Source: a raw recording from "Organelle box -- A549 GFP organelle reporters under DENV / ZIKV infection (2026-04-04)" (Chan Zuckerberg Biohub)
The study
Live A549 human lung adenocarcinoma cells, each well carrying one GFP-tagged organelle marker (seven in all), were imaged in 3D on a spinning-disk confocal under three conditions: uninfected, Dengue virus and Zika virus. The collection allows organelles to be compared across conditions; for this marker there is one well per condition, with nine fields each.

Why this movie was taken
It is one field of the Zika virus well (C6), not chosen for what it shows. Left: GFP-tagged RPL36, a marker for ribosomes, as a maximum projection that may not span the whole cell depth (gamma 0.7, fixed contrast; the brightest parts can saturate). Right: label-free phase of the same field, one plane. No channel reports which cells are infected. There are 5 frames, at 0, 6, 12, 18 and 24 h after the first; filming began a few hours after virus was added, at an unstated dose. Scale 0.352 µm per pixel. Cells can move, divide or detach unseen between frames. Bleaching, drift and focus are not corrected.

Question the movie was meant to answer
Do the distribution and brightness of the RPL36 signal, and the shape and number of the cells, change over 24 h in the Zika virus well, and how does this compare with the uninfected and Dengue virus wells?

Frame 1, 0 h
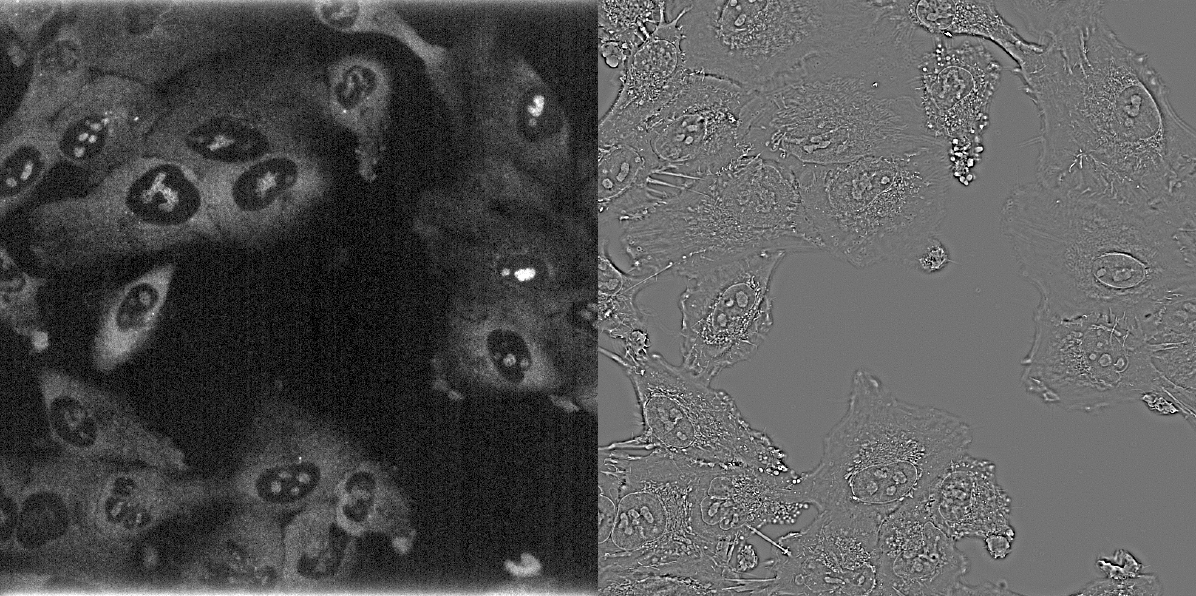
These A549 lung epithelial cells carry GFP on RPL36, a protein of the large (60S) ribosomal subunit, so the label follows both ribosome manufacture and the finished pool. RPL36 is made in the cytoplasm, imported into the nucleus, built onto pre-ribosomal RNA in nucleoli, and exported within 60S subunits that translate mRNA freely or on the ER. Zika virus depends on this machinery: its RNA genome is translated on ER-bound ribosomes and copied in remodelled ER membrane. In other work, infection also curbs host translation and can kill cells; the movie asks whether either shows here.

At this start, a few hours after virus was added, the cells look largely intact. Most are flat and spread in patches around open substrate, and RPL36 fills the cytoplasm and several nucleoli per nucleus, leaving the nucleoplasm dark, as expected if subunits leave quickly after assembly. Cells differ already: two have intensely bright, compact nucleoli over dim cytoplasm, perhaps from slower assembly or export, or excess tagged protein, whereas an isolated spindle-shaped cell has brighter cytoplasm and faint nucleoli, partly perhaps because it is thicker. One cell has a beaded, retracted-looking tail, and a few shrunken bodies are probably dying cells or fragments. Without an infection reporter, none of this can be assigned to Zika.

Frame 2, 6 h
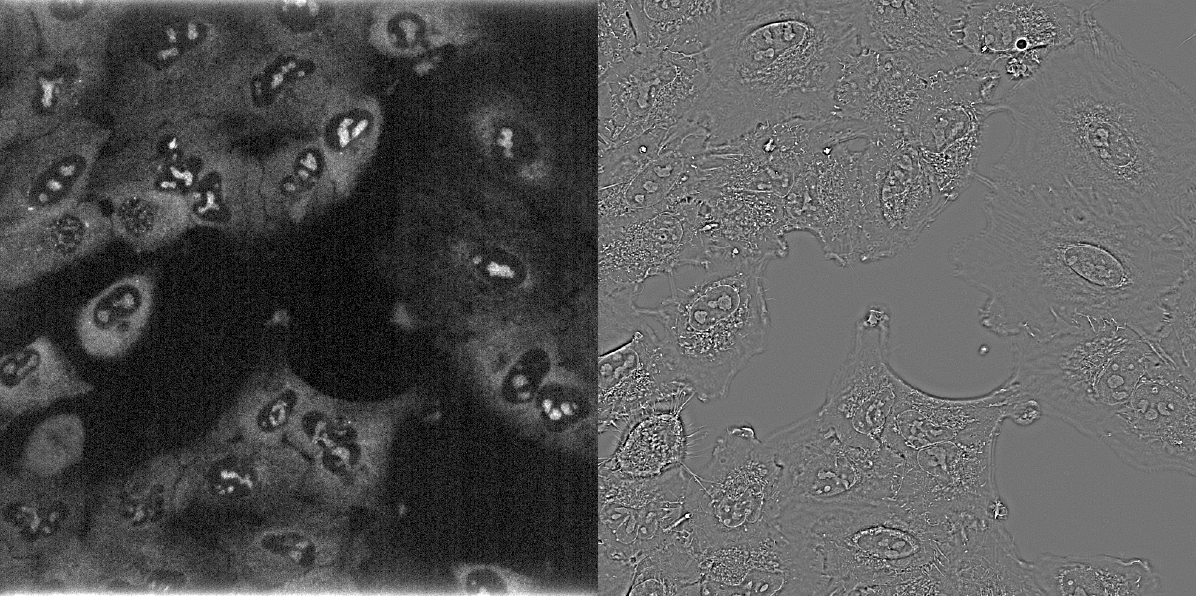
The population is still growing, spreading and making ribosomes, with no change that points clearly to Zika. The cells have advanced into the open substrate, leaving roughly a third less of it bare. One cell at the lower left has rounded up, with fine fibres still tethering it to the substrate, and its RPL36 is nearly even with no nucleoli. It is probably in mitosis, when rRNA synthesis stops, nucleoli disperse and nuclear envelope breakdown lets ribosomes surround the chromosomes. Two neighbouring cells at the edge of the upper patch have small nuclei full of fine RPL36 specks instead of large nucleoli. They are probably recent daughters rebuilding nucleoli from scattered precursors, though the division itself fell between frames. Zika can disrupt nucleoli in neural cells [PMC5709411], but similar mitotic cells and a similar specked pair occur in uninfected fields.

Elsewhere nucleoli remain distinct and cytoplasmic RPL36 remains diffuse, so nothing shows a block in assembly or export. The former spindle-shaped cell is rounder, with clearer nucleoli. The lower patch now pulls a smooth, concave edge between two anchored protrusions, consistent with actomyosin tension. Several crowded nuclei are lobed; uninfected cells show this too, so it is probably a trait of crowded A549 cells.

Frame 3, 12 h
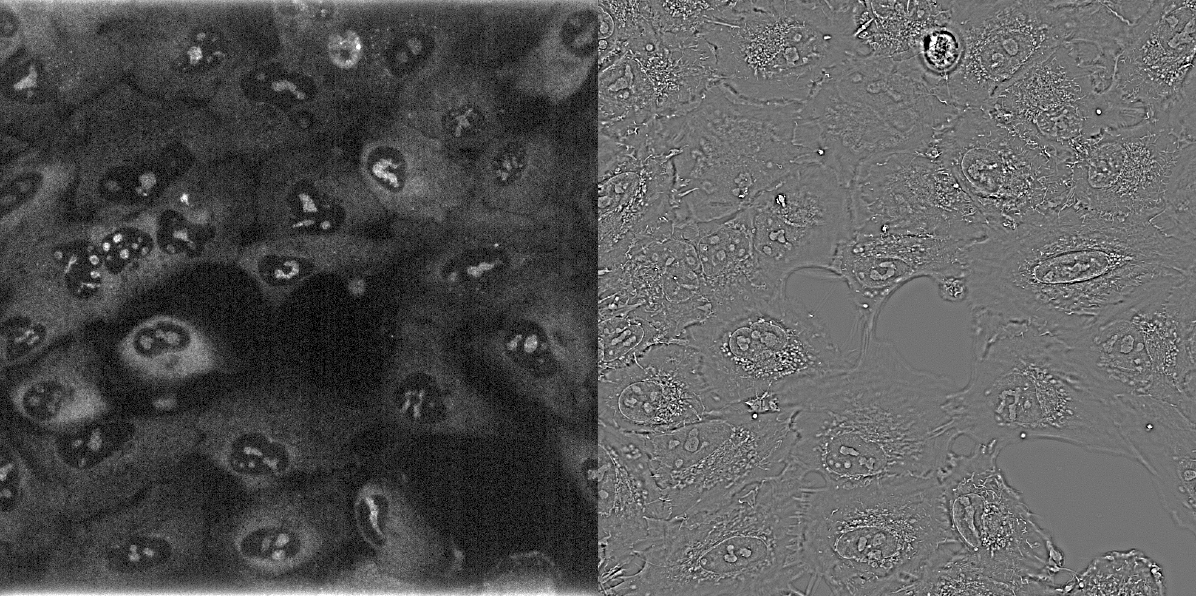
The cells are closing the open substrate while still making ribosomes, so the population as a whole shows no Zika-like collapse. Thin lamellae have spread across most of the central gap, and a cell from the upper patch reaches a slender process toward the lower one. Bare substrate has more than halved since 6 h; two pockets remain in the centre, and a larger opening of about 2,000 µm² persists at lower right. The tensed concave edge is gone.

Two neighbours in the same place relative to other cells, probably the pair that held fine RPL36 specks at 6 h, now carry several bright nucleoli in a dark nucleoplasm. Those in one nucleus are nearly all round; the other also has elongated pieces. This supports the reading of them as recent daughters: small precursors have probably fused around active rDNA as rRNA synthesis resumed. The rounded cell at lower left is no longer seen; it may have divided and respread, but its daughters cannot be identified.

The bright isolated cell has shifted toward the gap by about 20 µm, roughly as nearby cells have, so this may be collective movement or partly a shift of the field. It has a small RPL36-poor area beside its nucleus, perhaps the Golgi region, a vacuole or remodelled membrane. Near the top, a compact round cell with patchy RPL36 is probably dying: at about 12 µm across it is much smaller than the mitotic-looking cell of 6 h (about 21 µm). Infection cannot be assigned.

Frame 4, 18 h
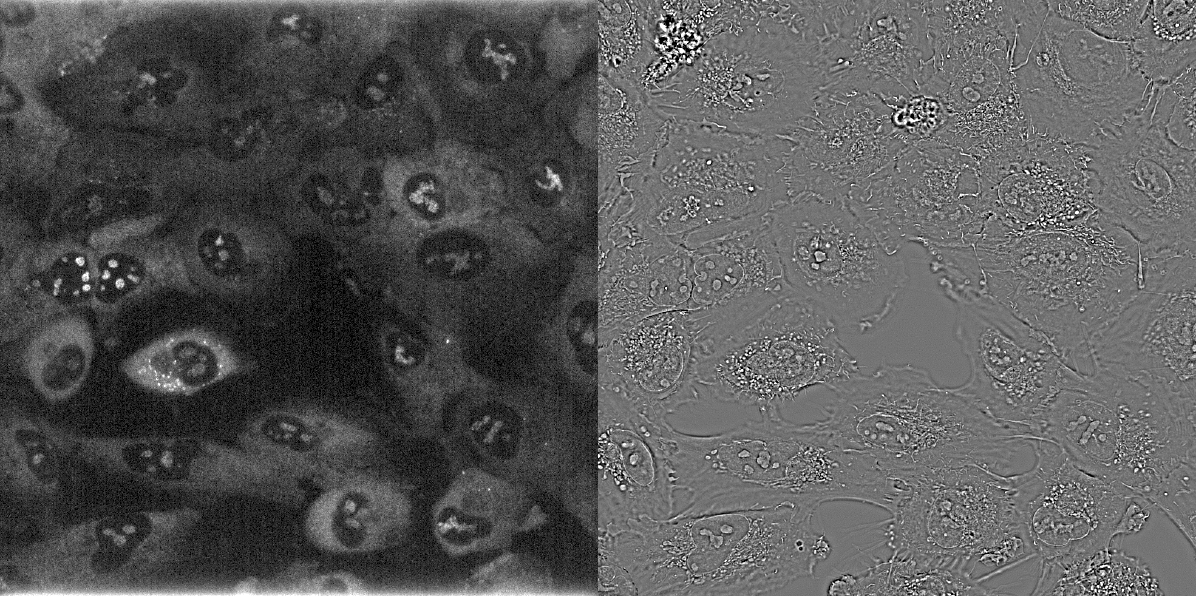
Most cells are still making ribosomes, with bright nucleoli in dark nucleoplasm and diffuse cytoplasmic RPL36, but individual cells now look stressed or remodelled. The bright isolated cell has gained many RPL36 specks, most of them crowded around a rounded RPL36-poor zone on one side of its nucleus, the kind of zone it showed smaller at 12 h. Its nucleoli stay dim relative to its cytoplasm. The specks may be lysosomes digesting ribosomes, or aggregated tagged protein gathered near the microtubule-organizing centre. In A549 cells, Zika replication membranes also cluster on one side of the nucleus in aggresome-like bodies [PMC13288479], which would fit the zone but is not shown here. Classic stress granules are less likely, because they hold mainly small subunits and Zika suppresses them [PMC5225315]. Its left neighbour has the same bright cytoplasm, dim nucleoli and a small RPL36-poor patch, without the specks.

Near the bottom edge, one cell's nucleus is indented beside a rounded, slightly RPL36-poor zone filled with granules. A replication compartment, the Golgi region or a vacuole could each dent it this way.

Near the top, two granular clumps with weak RPL36 are probably dead cells breaking up. One may be the round cell seen at 12 h, which would favour death over mitosis.

Gap closure is uneven: the slender process has withdrawn and new slits have opened, but cells now occupy much of the lower-right space and less bare substrate remains overall than at 12 h. The presumed daughters keep bright nucleoli, now mostly round in both. There is still no population-wide collapse.

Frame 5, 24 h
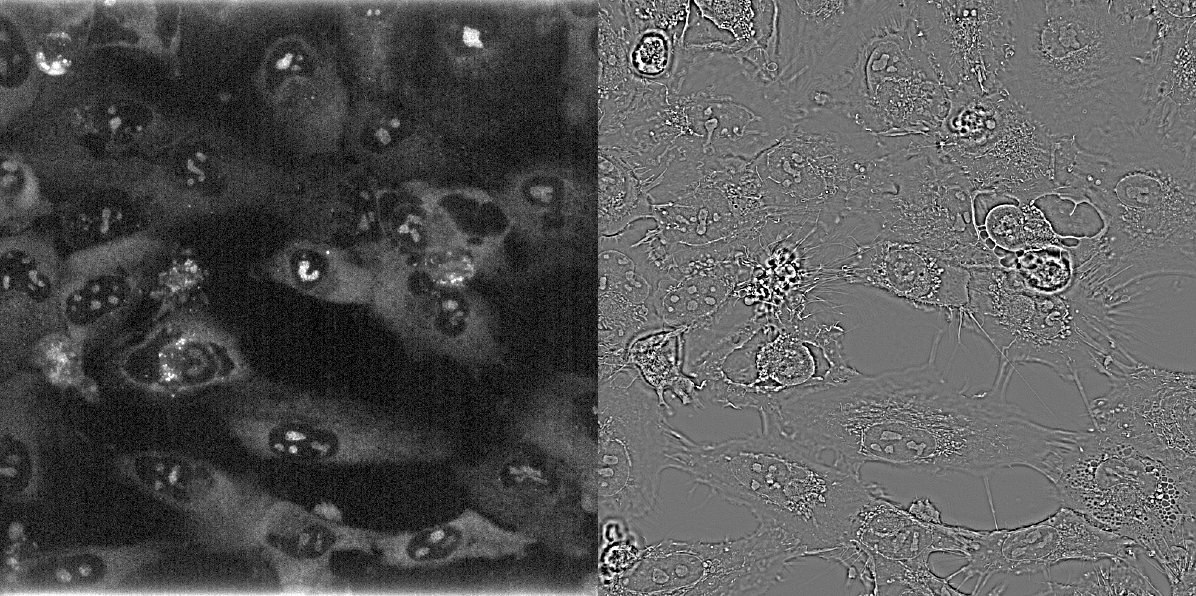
Cell damage has accelerated, and the monolayer is opening again. The bright, speckled cell now has large RPL36-free crescents around its nucleus, matched in phase by smooth, clear spaces. These are probably fluid-filled vacuoles that exclude ribosomes; its specks remain packed on one side, squeezed against the nucleus. A cell right of centre has similar vacuoles pressing on its nucleus, and a cell at lower right is filled with much smaller vacuoles, a foamy cytoplasm visible only in phase, while its nucleoli stay distinct. In other work, Zika drives paraptosis-like death with massive vacuoles from swollen ER [PMC7508361], which would fit, but stress, endolysosomal swelling or, in the foamy cell, lipid droplets could look similar.

About six shrunken, granular bodies, against two clumps at 18 h, are probably dying cells or remains; several have patchy, bright RPL36. One lies against the vacuolated cell right of centre. Another is where the left neighbour of the speckled cell, with the same bright cytoplasm and dim nucleoli, had been intact at 18 h. Survivors have narrowed and pulled back, leaving thin retraction fibres across wider gaps.

Yet most remaining nuclei keep bright nucleoli and diffuse cytoplasmic RPL36, so a general loss of ribosome assembly is not evident. Two uninfected fields at this time are still filling in, with no such vacuoles or granular remains, so infection is a likely cause. Two Dengue fields also contain granular remains, and one a vacuolated cell, so the damage is not specific to Zika, and no single cell here is known to be infected.

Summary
RPL36-GFP follows the 60S ribosomal subunit from nucleolar assembly to the cytoplasmic pool, the machinery Zika needs to translate its genome. At 0 h, spread A549 cells surrounded open substrate, with labelled nucleoli, dark nucleoplasm and diffuse cytoplasmic RPL36. At 6 h, one rounded cell without nucleoli was probably in mitosis, and two neighbours with fine nuclear specks were probably recent daughters. By 12 h, what is probably that pair carried several bright nucleoli, and lamellae had closed much of the gap. At 18 h, assembly still looked intact in most cells, but a bright isolated cell had gained RPL36 specks around a ribosome-poor zone beside its nucleus, and debris suggested death. By 24 h, that cell and another right of centre contained large RPL36-free vacuoles, a third was foamy, about six shrunken granular bodies were present, and survivors had pulled back on retraction fibres. The field thus went from spreading to local damage while most remaining cells kept labelled nucleoli. Comparison fields make infection a likely cause, but not in any identified cell.

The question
Distribution changes in individual cells: specks at 18 h, then vacuoles excluding RPL36 and bright, patchy remains at 24 h. Most other cells keep the nucleolar and cytoplasmic pattern throughout. Brightness over cell-covered area is flat to 18 h, then about 15% lower at 24 h. Shape changes from spreading to narrowing and retraction: bare substrate falls from about 27% of the field to 5% at 18 h, then rises to 8%. Nuclei in view number very roughly 23 at 0 h, 30 at 12 h and 23 intact at 24 h, but division, migration and death cannot be separated.

Against other wells, in a few fields only: two uninfected fields keep closing to 24 h, without large vacuoles or granular remains, and their RPL36 rises from 18 to 24 h. A second Zika field and two Dengue fields show granular remains, and the Zika field and one Dengue field a vacuolated cell; RPL36 dips by about 10 to 20% in all three. The second Zika field does not reopen, so retraction varies. Damage thus separates infected from uninfected wells, but not clearly Zika from Dengue. With one well per condition, density and cell thickness differing, and focus uncorrected, the brightness difference is only suggestive.

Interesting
1. The bright cell showed a ribosome-poor zone beside its nucleus at 12 h, specks around it at 18 h and vacuoles at 24 h. Aggresome-like gathering of misfolded protein or replication membrane, known in Zika-infected A549 cells [PMC13288479], might precede swelling. Specks alone are a poor predictor: in another Zika field a heavily specked cell at 0 h seems still intact at 24 h, and here the second vacuolated cell had no obvious specks at 18 h. Image every few minutes with ER, lysosome and aggresome markers, then stain for Zika proteins.

2. That cell and its left neighbour both had bright cytoplasm and nucleoli dimmer than it at 18 h; by 24 h one was vacuolated and the other shrunken. High tagged-protein load, or slower ribosome production, might predispose cells to stress. This is weak: two cells, thickness a confounder, and the second vacuolated cell had bright nucleoli. Track nucleolar-to-cytoplasmic ratio against fate in all three wells, with 5-ethynyl uridine labelling of new rRNA.

3. The presumed daughters' nucleoli were many, bright and mostly round by 18 h, while many neighbours' were irregular. By 24 h, what is probably the same pair has dimmer nucleoli, irregular in one nucleus. This favours a passing stage after division over a lasting fall in RNA polymerase I activity, which rounds nucleoli in other work. I am fairly confident of the shapes, less of the cells' identity. Follow divisions at short intervals, measure new rRNA and compare with low-dose actinomycin D.

